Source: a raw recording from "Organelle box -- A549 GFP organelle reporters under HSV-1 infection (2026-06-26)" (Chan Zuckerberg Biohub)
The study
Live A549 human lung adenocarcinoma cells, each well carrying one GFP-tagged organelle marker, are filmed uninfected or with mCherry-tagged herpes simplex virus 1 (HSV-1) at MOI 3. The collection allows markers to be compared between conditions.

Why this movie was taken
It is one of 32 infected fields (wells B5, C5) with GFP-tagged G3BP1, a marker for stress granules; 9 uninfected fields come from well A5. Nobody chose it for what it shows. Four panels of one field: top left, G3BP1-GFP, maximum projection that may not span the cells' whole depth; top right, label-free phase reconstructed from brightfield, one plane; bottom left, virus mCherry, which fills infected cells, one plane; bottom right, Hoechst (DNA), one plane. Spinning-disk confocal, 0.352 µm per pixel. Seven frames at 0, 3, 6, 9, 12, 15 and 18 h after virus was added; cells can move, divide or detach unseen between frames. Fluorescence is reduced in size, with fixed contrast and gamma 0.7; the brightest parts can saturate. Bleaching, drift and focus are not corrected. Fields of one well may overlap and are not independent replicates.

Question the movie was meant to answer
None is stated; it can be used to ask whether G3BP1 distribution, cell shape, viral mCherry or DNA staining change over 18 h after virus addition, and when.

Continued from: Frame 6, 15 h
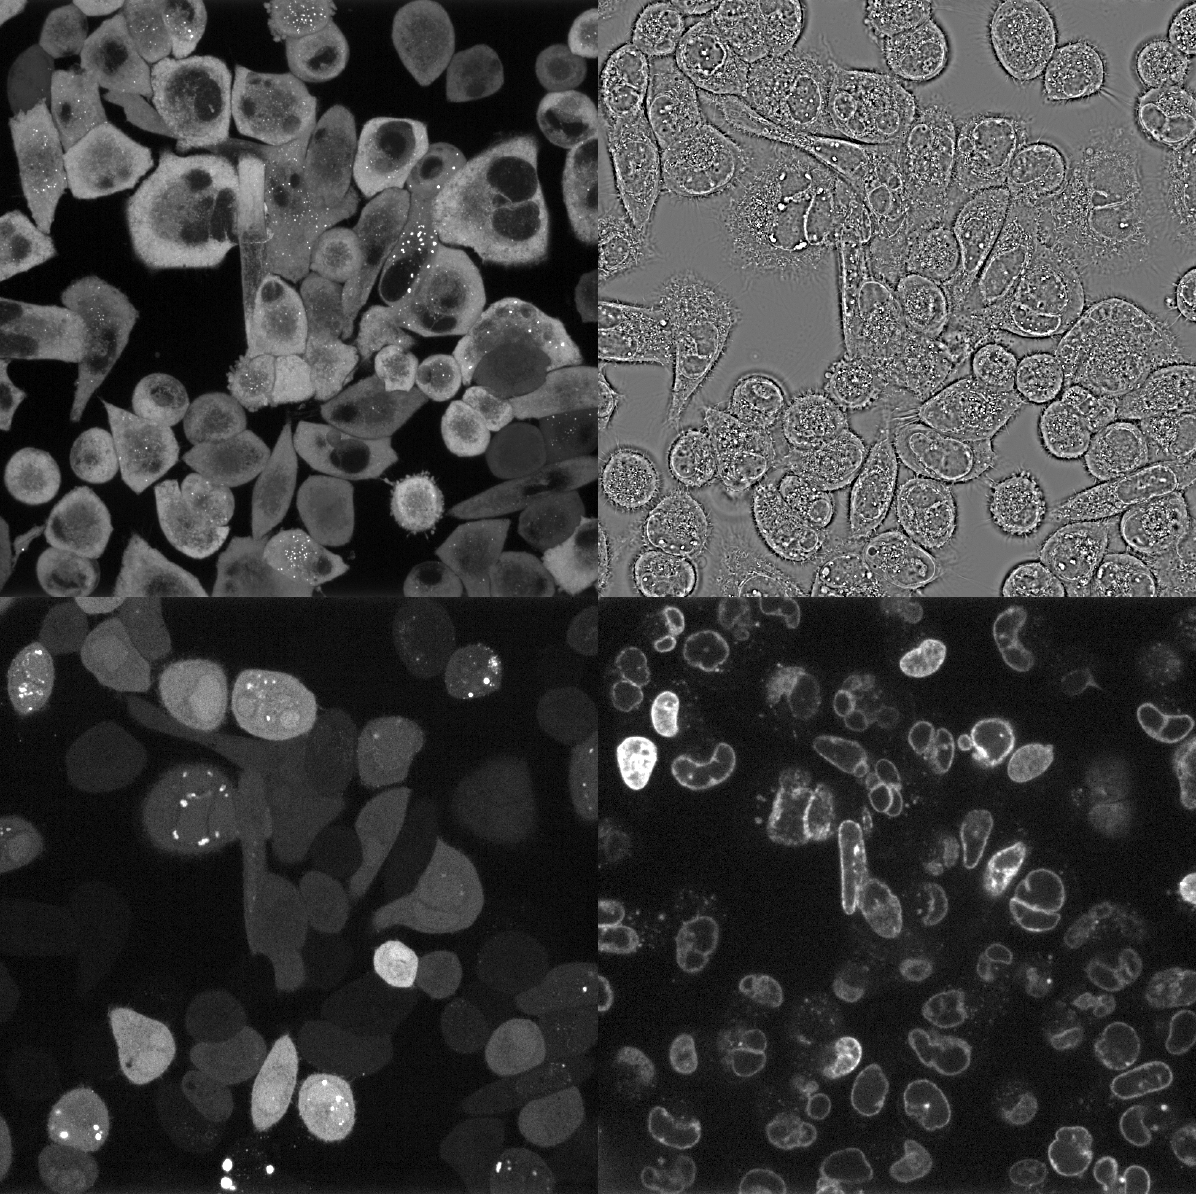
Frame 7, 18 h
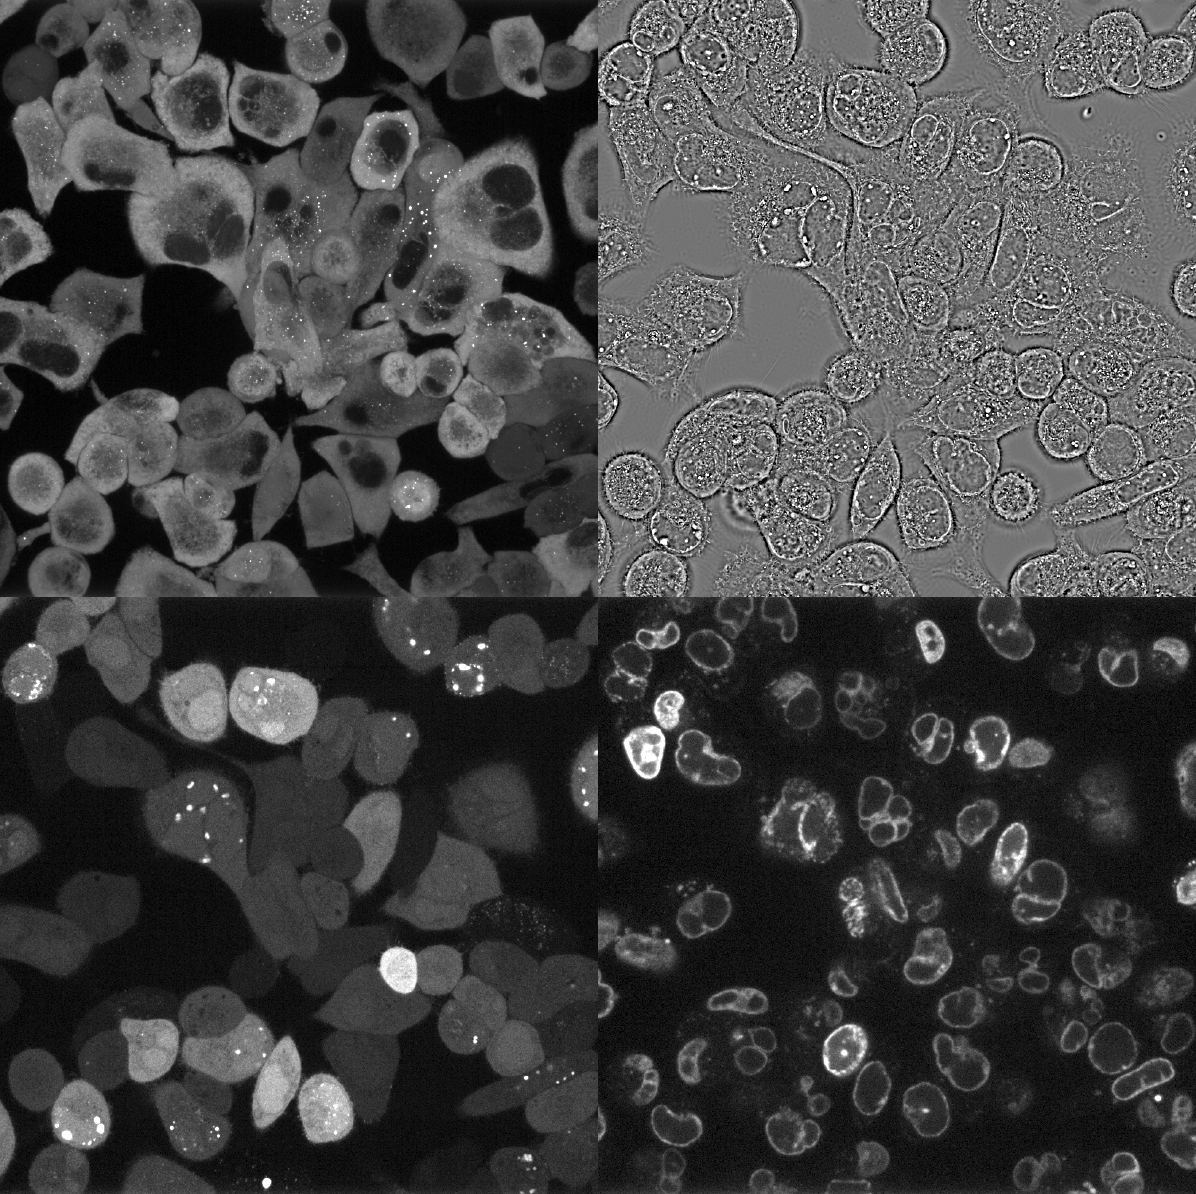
HSV-1 gene expression now spans most of the sheet. Cells that were faint at 15 h, including the large two-nucleus cell, are clearly mCherry-positive, and bright deposits have appeared or multiplied in several others. Hoechst rims persist, consistent with continued viral replication, yet most infected cells remain attached, so there is no wholesale lysis.

G3BP1 granules coexist with modest reporter in some cells: a large, moderately positive cell beside the multinucleate one carries a perinuclear cluster, so viral antagonism may be incomplete or late there. The broad mid-sheet cell stays largely clear, with a few faint puncta, while its mCherry has risen several-fold since 15 h. The granule-bearing spindle cell keeps its granules, and its mCherry remains faint and has barely risen, as slow or restrained viral expression would produce. A vacuolated granule-bearing cell shows mCherry specks over a weak diffuse signal, so attached or internalised viral material and its own expression are both possible. A granular cell at the lower edge has lost most puncta without clear reporter, so clearance need not require strong viral expression.

The multinucleate cell's mCherry now appears continuous with cells beside and below it, but sharp G3BP1 boundaries persist, leaving overlap as plausible as fusion.

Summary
G3BP1 is a cytoplasmic RNA-binding protein that gathers into stress granules when translation stalls, a response HSV-1 is known to oppose. At 0–3 h the A549 cells formed a nearly confluent sheet with mostly diffuse G3BP1 and no viral mCherry. By 6 h a minority had formed cytoplasmic puncta, probably stress granules, while cells drew in, some blebbed, and gaps opened; reporter was barely detectable in two cells. Viral reporter became clear at 9 h, in cells that mostly kept G3BP1 diffuse. It intensified by 12 h and reached most cells by 15–18 h, through slow primary infection, secondary spread or both. Hoechst shifted from filling nuclei to outlining them in more and more cells, as expected if replication compartments push chromatin outward. One broad cell cleared its granules by 12 h, before its reporter rose. Elsewhere granules coexisted with faint or modest reporter, and were sparsest in the brightest cells. Most cells stayed attached, so infection had not caused wholesale lysis.

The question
This movie answers the question partly. All four features change: G3BP1 puncta and cell retraction are clear by 6 h, mCherry is first traceable at 6 h, clear at 9 h and spreads through 18 h, and Hoechst rims are evident at 9 h and widespread by 15–18 h. G3BP1 redistribution is limited to some cells, and the brightest mCherry cells mostly remain diffuse. Two uninfected fields show no comparable granule-filled cells, lasting retraction or Hoechst rims; their cells keep dividing and spreading. Two other infected fields, one per well, repeat the sequence, so the changes go with infection. The uninfected fields began sparser and come from one well, and the movie cannot show whether virus acts within each responding cell or through its neighbours. Three-hour gaps blur onset times and cell identities. Overall G3BP1 dimming is not interpretable, since bleaching and focus are uncorrected.

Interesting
1. The broad mid-sheet cell holds about 30 granules at 6–9 h, drops to about 7 by 12 h without reporter, turns faintly mCherry-positive at 15 h and clearly bright by 18 h. Translation may recover before the reporter can accumulate, or early viral antagonists may dissolve the granules. The order is clear in this cell; the cause is unknown. Small G3BP1 puncta could also be RNase L-dependent bodies (PMC7008361). Test with ICP4, PABPC1 and eIF4G staining, PKR and RNase L knockouts, and tracking at minutes per frame.

2. The touching round pair, possibly sisters, diverges: one member expresses mCherry by 9 h and becomes intensely bright, while the other is only just detectable at 12 h and still several-fold dimmer at 18 h. Viral dose or innate state might set the pace. The timing difference is clear; their kinship is a guess. Test by tracking divisions before infection and counting incoming genomes.

3. The multinucleate mid-sheet cell collects mCherry deposits along abutting nuclear borders at 15–18 h. These may be viral protein accumulations at nuclear envelopes. Location is moderately certain in one plane; identity is unknown. Test with lamin and capsid staining, z-stacks and electron microscopy; frequent imaging with a membrane marker would test whether fusion contributed.

